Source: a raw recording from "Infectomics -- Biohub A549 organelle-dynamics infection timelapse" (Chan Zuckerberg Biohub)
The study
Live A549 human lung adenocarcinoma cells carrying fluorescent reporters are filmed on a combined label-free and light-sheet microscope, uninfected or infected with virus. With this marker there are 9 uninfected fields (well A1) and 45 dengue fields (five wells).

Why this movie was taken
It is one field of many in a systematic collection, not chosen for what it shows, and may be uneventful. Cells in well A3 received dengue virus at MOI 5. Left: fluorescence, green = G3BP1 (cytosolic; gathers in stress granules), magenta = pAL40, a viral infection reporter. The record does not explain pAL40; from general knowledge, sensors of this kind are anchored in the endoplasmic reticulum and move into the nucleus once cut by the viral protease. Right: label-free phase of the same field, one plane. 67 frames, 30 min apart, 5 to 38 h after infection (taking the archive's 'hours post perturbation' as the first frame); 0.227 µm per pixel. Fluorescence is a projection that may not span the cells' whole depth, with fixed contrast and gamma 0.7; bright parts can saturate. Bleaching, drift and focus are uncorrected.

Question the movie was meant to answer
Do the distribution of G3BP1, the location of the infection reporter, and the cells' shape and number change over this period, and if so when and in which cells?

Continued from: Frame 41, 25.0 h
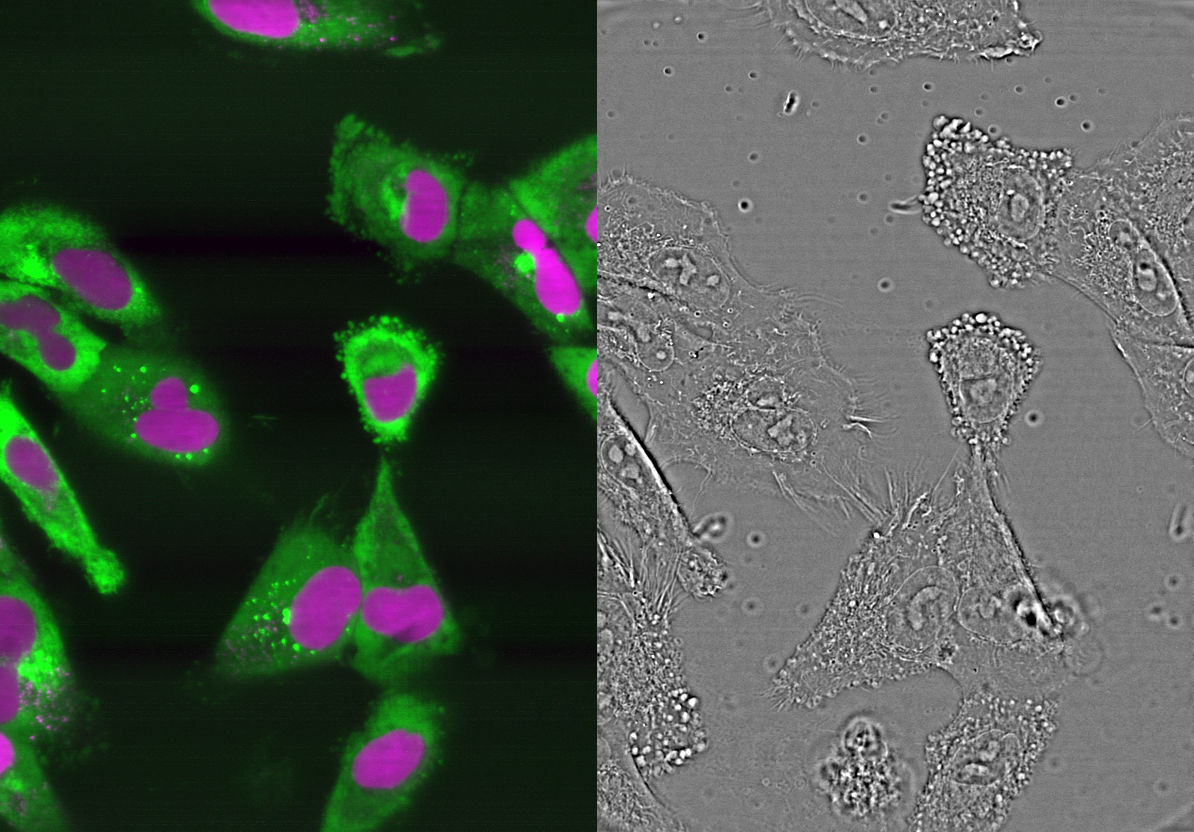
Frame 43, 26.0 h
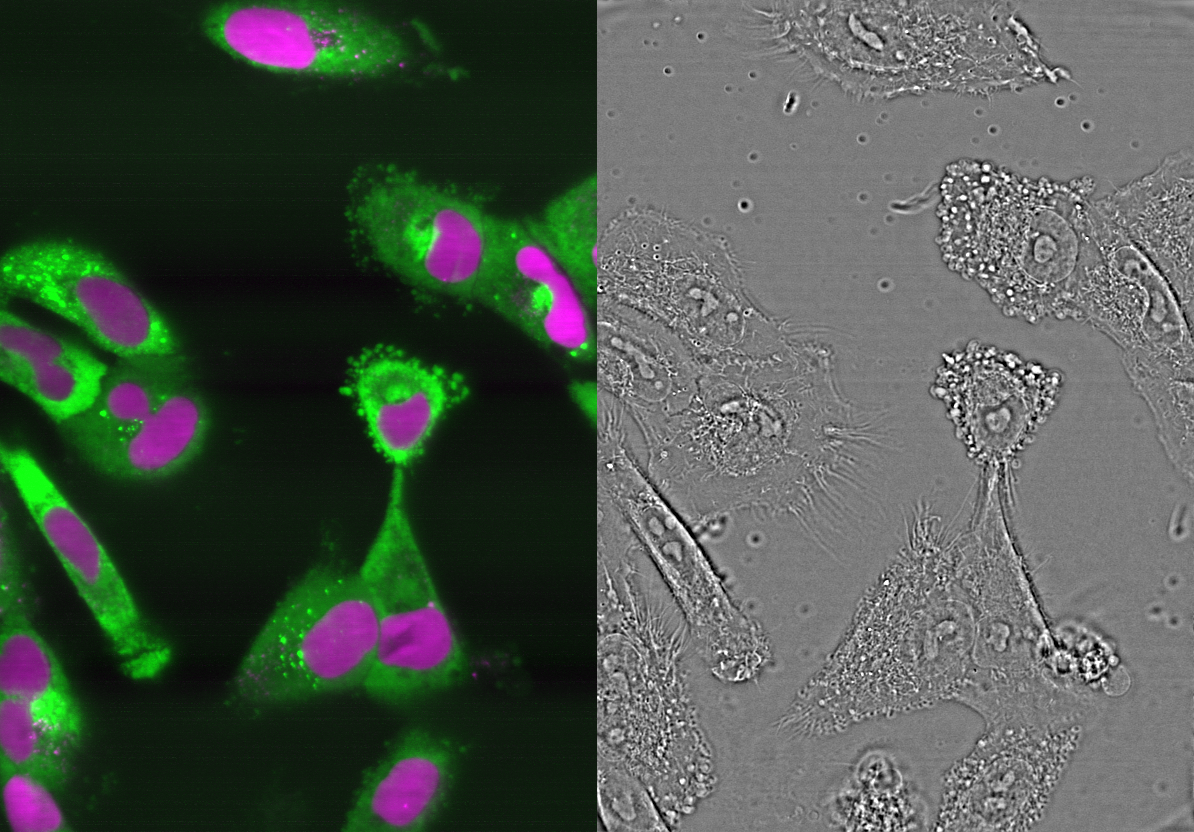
Stress granules are now changing in opposite directions in neighbouring cells. The lobed-nucleus cell loses most of its foci, starting by 25.5 h, until a few mainly small ones remain, many in the cleft between its nuclear bodies. Dissolution, as some translation resumes or G3BP1 is released, is more likely than continued fusion, because the large granules go too; the coarsening seen at 25 h was therefore short-lived. Its nuclei keep pAL40, so granule loss does not mean that infection has cleared. The uppermost cell of that cluster instead fills with perinuclear foci at 25.5 h. This is the elongated daughter that formed foci at 18 h and had lost most of them by 21.5 h, so one cell has assembled granules twice, as expected if translation stalls repeatedly. The surviving responder keeps its foci.

In the right-hand hourglass cell, the compact G3BP1 body loosens into a patchy cluster within the nuclear bend. The upper blebbing cell also gathers G3BP1 in its nuclear hollow, perhaps cytosol confined between membranes.

The spindle cell migrates, renewing a G3BP1-filled ruffle at its front. None visibly dies or divides.

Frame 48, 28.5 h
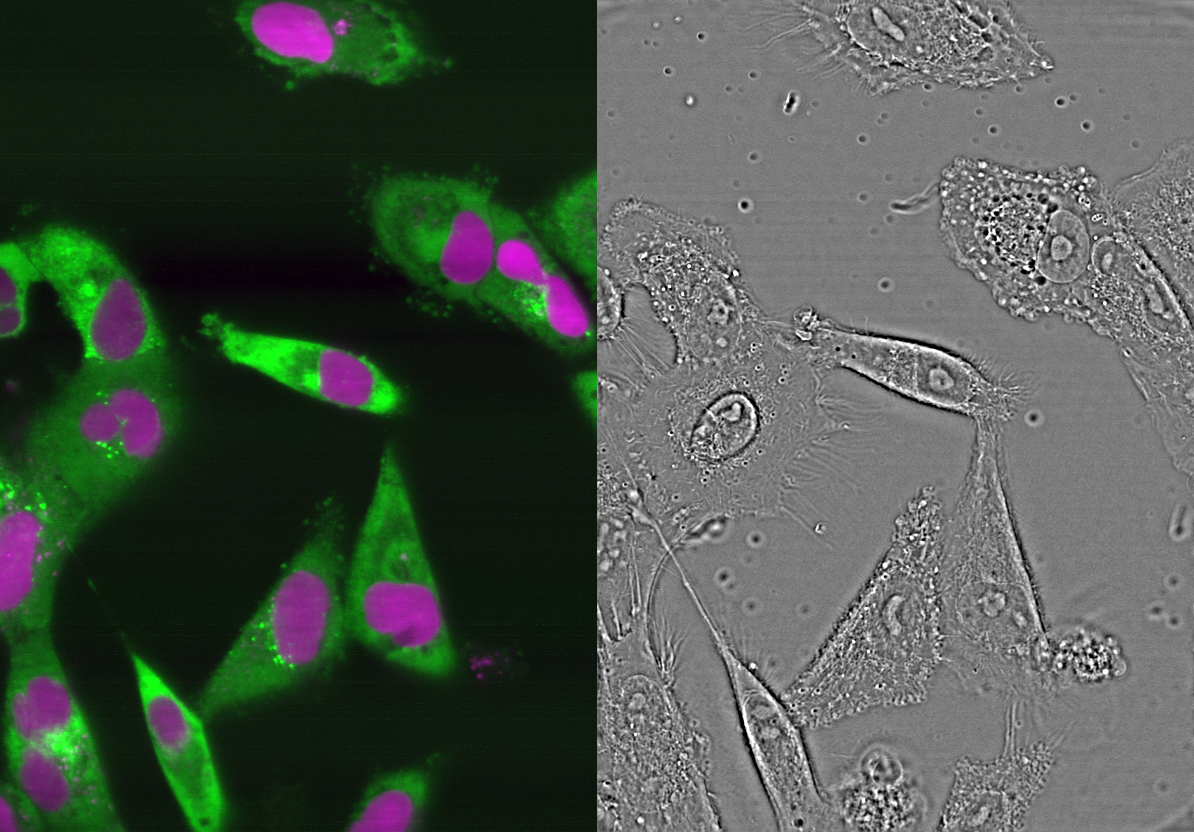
The blebbing sister recovers again: its blebs collect at one end by 26.5 h, and it stretches into a largely smooth spindle by 28.5 h with its nucleus intact. This probably reflects relaxing cortical contraction and renewed polarity, so its repeated blebbing has not been a path to death. The G3BP1-filled tip of its chain neighbour withdraws at 28.5 h, although phase still shows thin contact.

The upper blebbing cell develops a new change. From 27 h, dark vesicle-like bodies crowd the zone beside its nucleus, while G3BP1 there loses its bright patch. Vacuolated ER or endolysosomes are plausible; phase cannot separate these from lipid droplets or prove a viral origin.

Stress granules keep diverging. The uppermost cluster cell loses most of its small foci by 28 h, leaving diffuse G3BP1 and a few larger patches, while the lobed-nucleus cell and surviving responder retain small perinuclear foci. All three keep nuclear pAL40. The migrating spindle cell draws out a long, thin tail; none visibly divides or dies.

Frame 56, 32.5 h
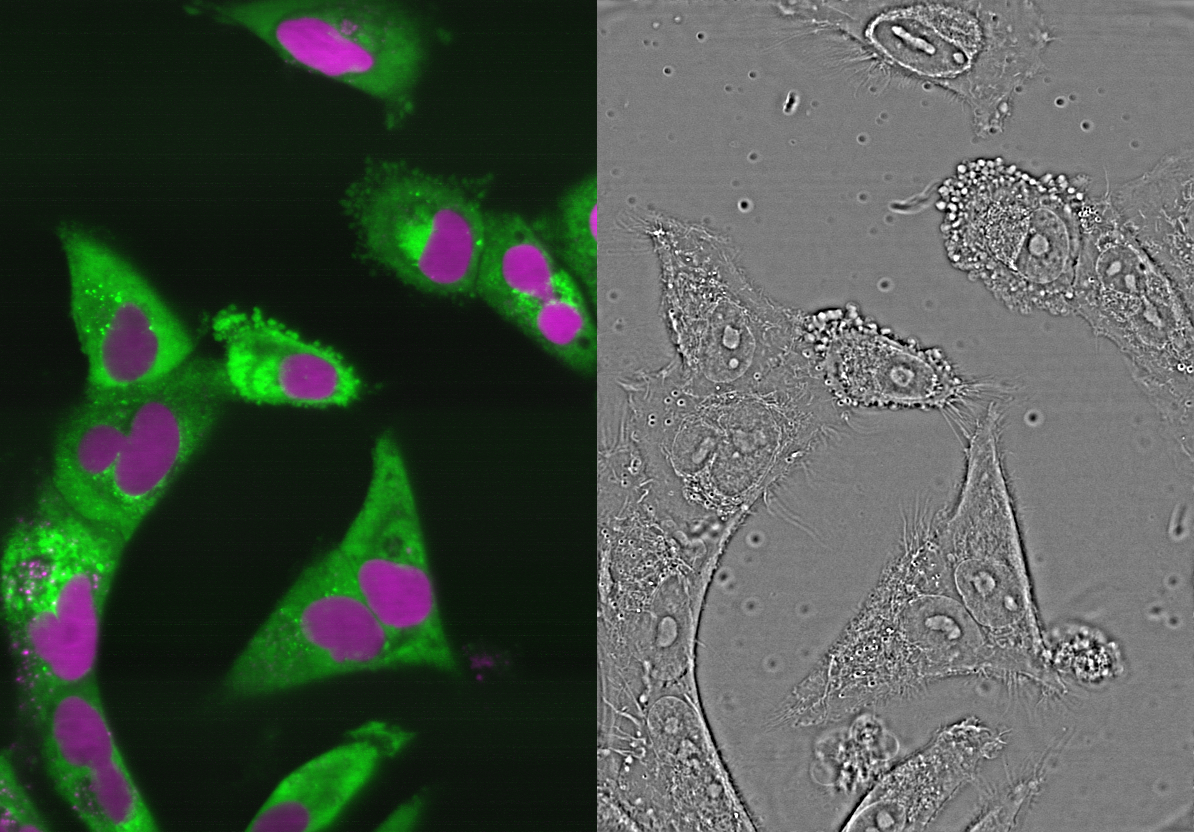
Stress granules are now dissolving in the surviving first responder, the spread cell paired with the blebbing sister's chain neighbour. Its foci, first seen at 19.5 h, are still clustered beside the nucleus at 29 h, thin to scattered ones by about 31 h and are nearly gone by 32.5 h, so this episode has lasted some 11 to 13 hours. Its nuclear pAL40 has meanwhile fallen to roughly half its 20 h level while the isolated upper cell's has not, so less sensor supply or faster turnover is more likely than bleaching alone. Resumed translation could explain the granule loss, but in other work dengue suppresses granules while host translation stays repressed (PMC5225315); the marker cannot tell which. The lobed-nucleus cell trades its cleft foci for finer perinuclear specks, which fade after 31 h. The elongated daughter instead regains scattered foci from about 30.5 h, its third episode.

The left-edge cell behaves differently: coarse G3BP1 accumulates in its nuclear notch, mixed with pAL40 puncta. Crowded membranes or lysosomal aggregates fit better than ordinary granules.

The blebbing sister relapses from 30 h and is densely blebbed at 32.5 h, nucleus intact. Its neighbour's process reaches it again, then retracts. In the upper blebbing cell, the dark vesicles vanish by 29 h, so focus may have contributed to the vacuole reading, and G3BP1 refills the nuclear hollow. None visibly divides or dies.

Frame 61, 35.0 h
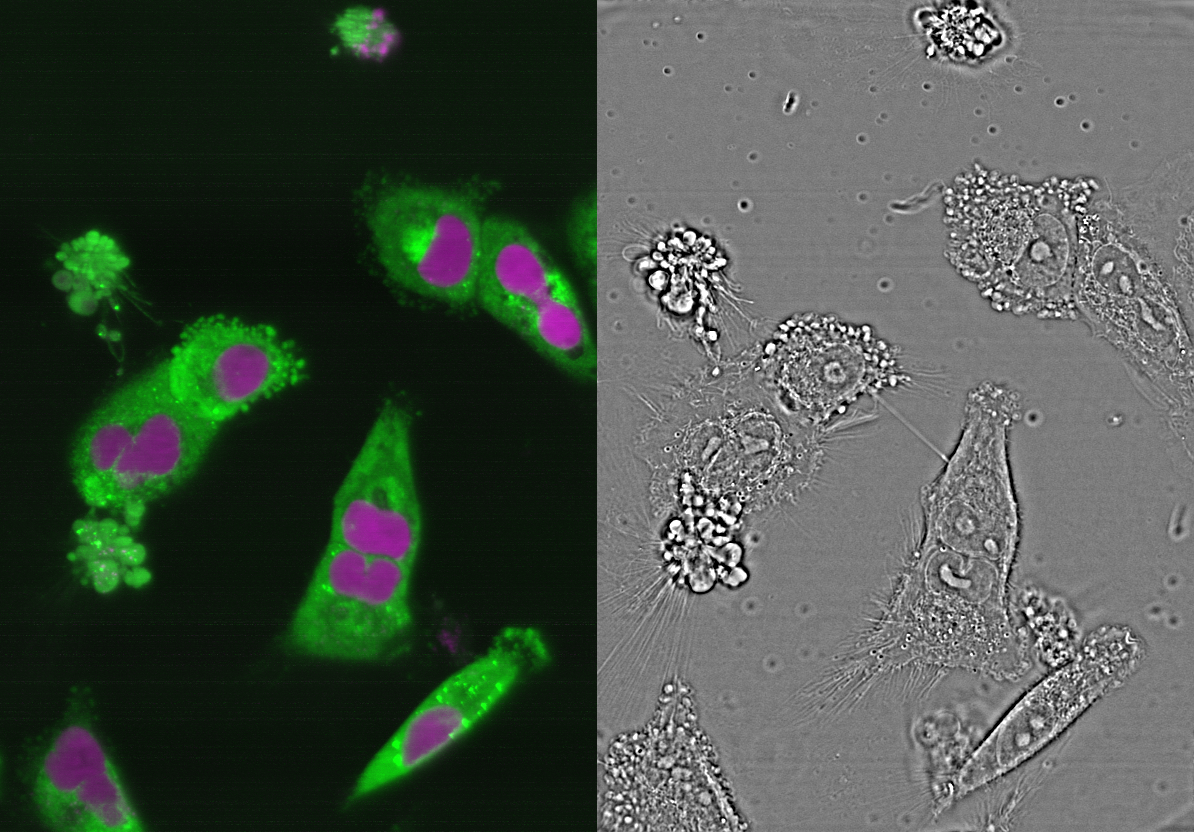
Three infection-reporter-positive cells now die, one after another and probably by apoptosis. The uppermost cluster cell, the elongated daughter whose foci came and went, collapses by 33 h, the top-edge cell by 34 h and the left-edge cell by 35 h. Each goes from a spread cell with an intact nucleus to a cluster of blebs within 30 minutes. Their pAL40 disperses or ends up in rounded bodies, as expected when nuclei break down, and no daughters follow. The first corpse still holds G3BP1 two hours later, unlike the binucleate cell, so its membrane stays sealed at first; its blebs then swell and dim.

All three had nuclear pAL40, which fits virus-linked death, but equally bright neighbours survive. G3BP1 differed beforehand, from a few foci to smooth to coarse clusters, so granules do not forecast the timing.

The spindle cell back at the lower edge, probably the earlier migrating one, gains G3BP1 foci from 34 h, probably new stress granules. The blebbing sister smooths, shows transient vacuoles from 33.5 to 34.5 h, then reblebs against the lobed-nucleus cell. The surviving responder and its chain neighbour contract together, and the responder's nucleus indents.

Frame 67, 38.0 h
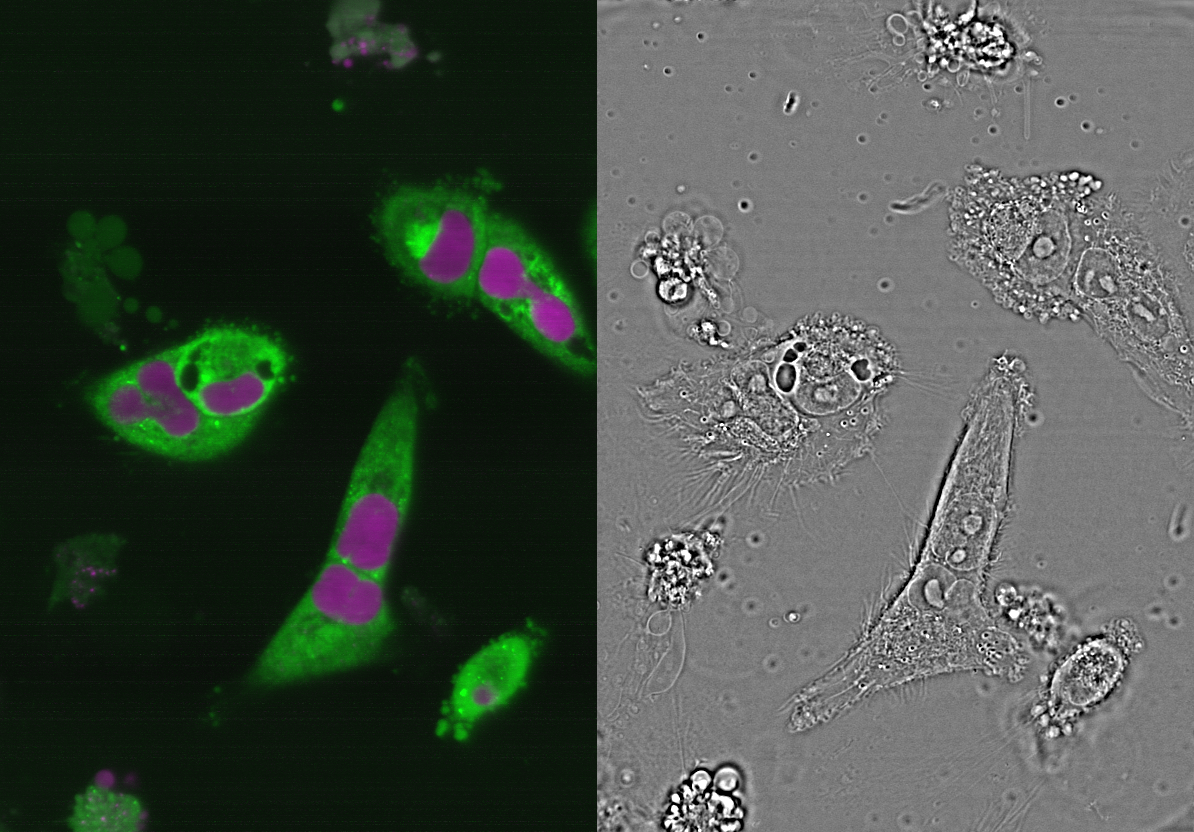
Death continues, now through two more infection-reporter-positive cells, while older corpses lose membrane integrity. The spindle cell keeps its G3BP1 foci until 36.5 h, then by 37 h shrinks to a small oval. Its pAL40 is confined to a small round nucleus, indicating pyknosis and probably apoptosis rather than mitosis; G3BP1 retention at 38 h suggests its membrane still holds. The bottom-edge cell is spread at 37 h and a blebbed corpse by 38 h. The left-edge corpse balloons and loses most G3BP1 by 36 h, probably secondary necrosis; the other two recent corpses fade more slowly.

The blebbing sister forms G3BP1-free vacuoles from about 37 h. They enlarge, with sharp walls in phase, and flatten its nucleus; swollen endosomes or ER are possible. The lobed-nucleus cell curves around it, but engulfment is unproven.

The surviving responder and its chain neighbour stretch and send out a long process. The responder, the first cell to release sensor, has lost nearly all its G3BP1 foci, and its nuclear pAL40, though still clear, is about half its 20 h level. Sensor release thus coexists with motility and survival more than 30 hours after it began.

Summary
These A549 cells start with G3BP1 dispersed in the cytosol, available to condense if translation initiation stalls, and pAL40 in an ER-like mesh, nuclear rims and bright puncta (5 h). Nuclear pAL40 rises in one cell from about 6.5 h, in its neighbour by 8 to 9 h, and more slowly in other cells from about 8 h. By 18 h it is strong in most cells that carry the sensor, as expected if NS2B-NS3 frees it. Infection does not stop early division: at least four cells divide between 9.5 and 14.5 h, some probably with released sensor.

G3BP1 foci, probably stress granules, appear from 13.5 h and spread to more cells between 18 and 26 h. They last under an hour in one responder but some 11 to 13 hours in the other, and come and go repeatedly in one daughter cell. At least seven cells die: the second responder at 19 h, the sensor-negative binucleate-looking cell at 21.5 h, and five reporter-positive cells between 33 and 38 h. The first responder is still alive and moving at 38 h.

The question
All three features change. pAL40 becomes nuclear cell by cell (5, 11 and 18 h frames); the binucleate-looking cell shows none because it carries almost no sensor. G3BP1 condenses in only some cells and often reversibly: foci are clear in the lobed-nucleus cell and surviving responder at 25 h, but few remain at 38 h. Number rises by division, then falls by death; the area occupied by G3BP1-containing cells roughly halves between 28 and 38 h, though field shift prevents an exact count. Neither nuclear pAL40 nor foci predict when a cell dies. In three uninfected fields, nuclear pAL40 stays low, G3BP1 foci stay few and the cells become more crowded, whereas two other dengue fields resemble this one. That supports infection as the cause, although uninfected cells come from one well and no viral antigen was measured in individual cells.

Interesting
1. Granules and released sensor follow different time courses. The first responder reaches high nuclear pAL40 eight hours before its foci form, then loses the foci; the elongated daughter assembles foci three times (18, 25.5 and about 30.5 h) before dying. Sporadically oscillating granules have been reported in dengue-infected hepatoma cells, and dengue can repress translation without granules (PMC5225315), so lost foci need not mean resumed translation. Confidence is moderate. Test with puromycin labelling, cycloheximide, and staining for eIF4G and dsRNA.

2. One sister cell blebs, smooths and reblebs from 13.5 h, then forms sharp-walled, G3BP1-free vacuoles from about 37 h, still with an intact nucleus. Blebbing here may reflect reversible actomyosin contraction rather than commitment to death. I am confident of the reversals, less so of the cause. Test with ROCK inhibition and with ER and endolysosomal markers.

3. Cells may die by different routes. The binucleate-looking cell swells and loses most G3BP1 within 30 minutes, whereas several others become blebbed corpses that retain it for one or more hours. This suggests early lysis versus apoptosis with later leakage. Confidence is moderate. Test with a caspase-3 reporter, a membrane-impermeant dye, and caspase or necroptosis inhibitors.

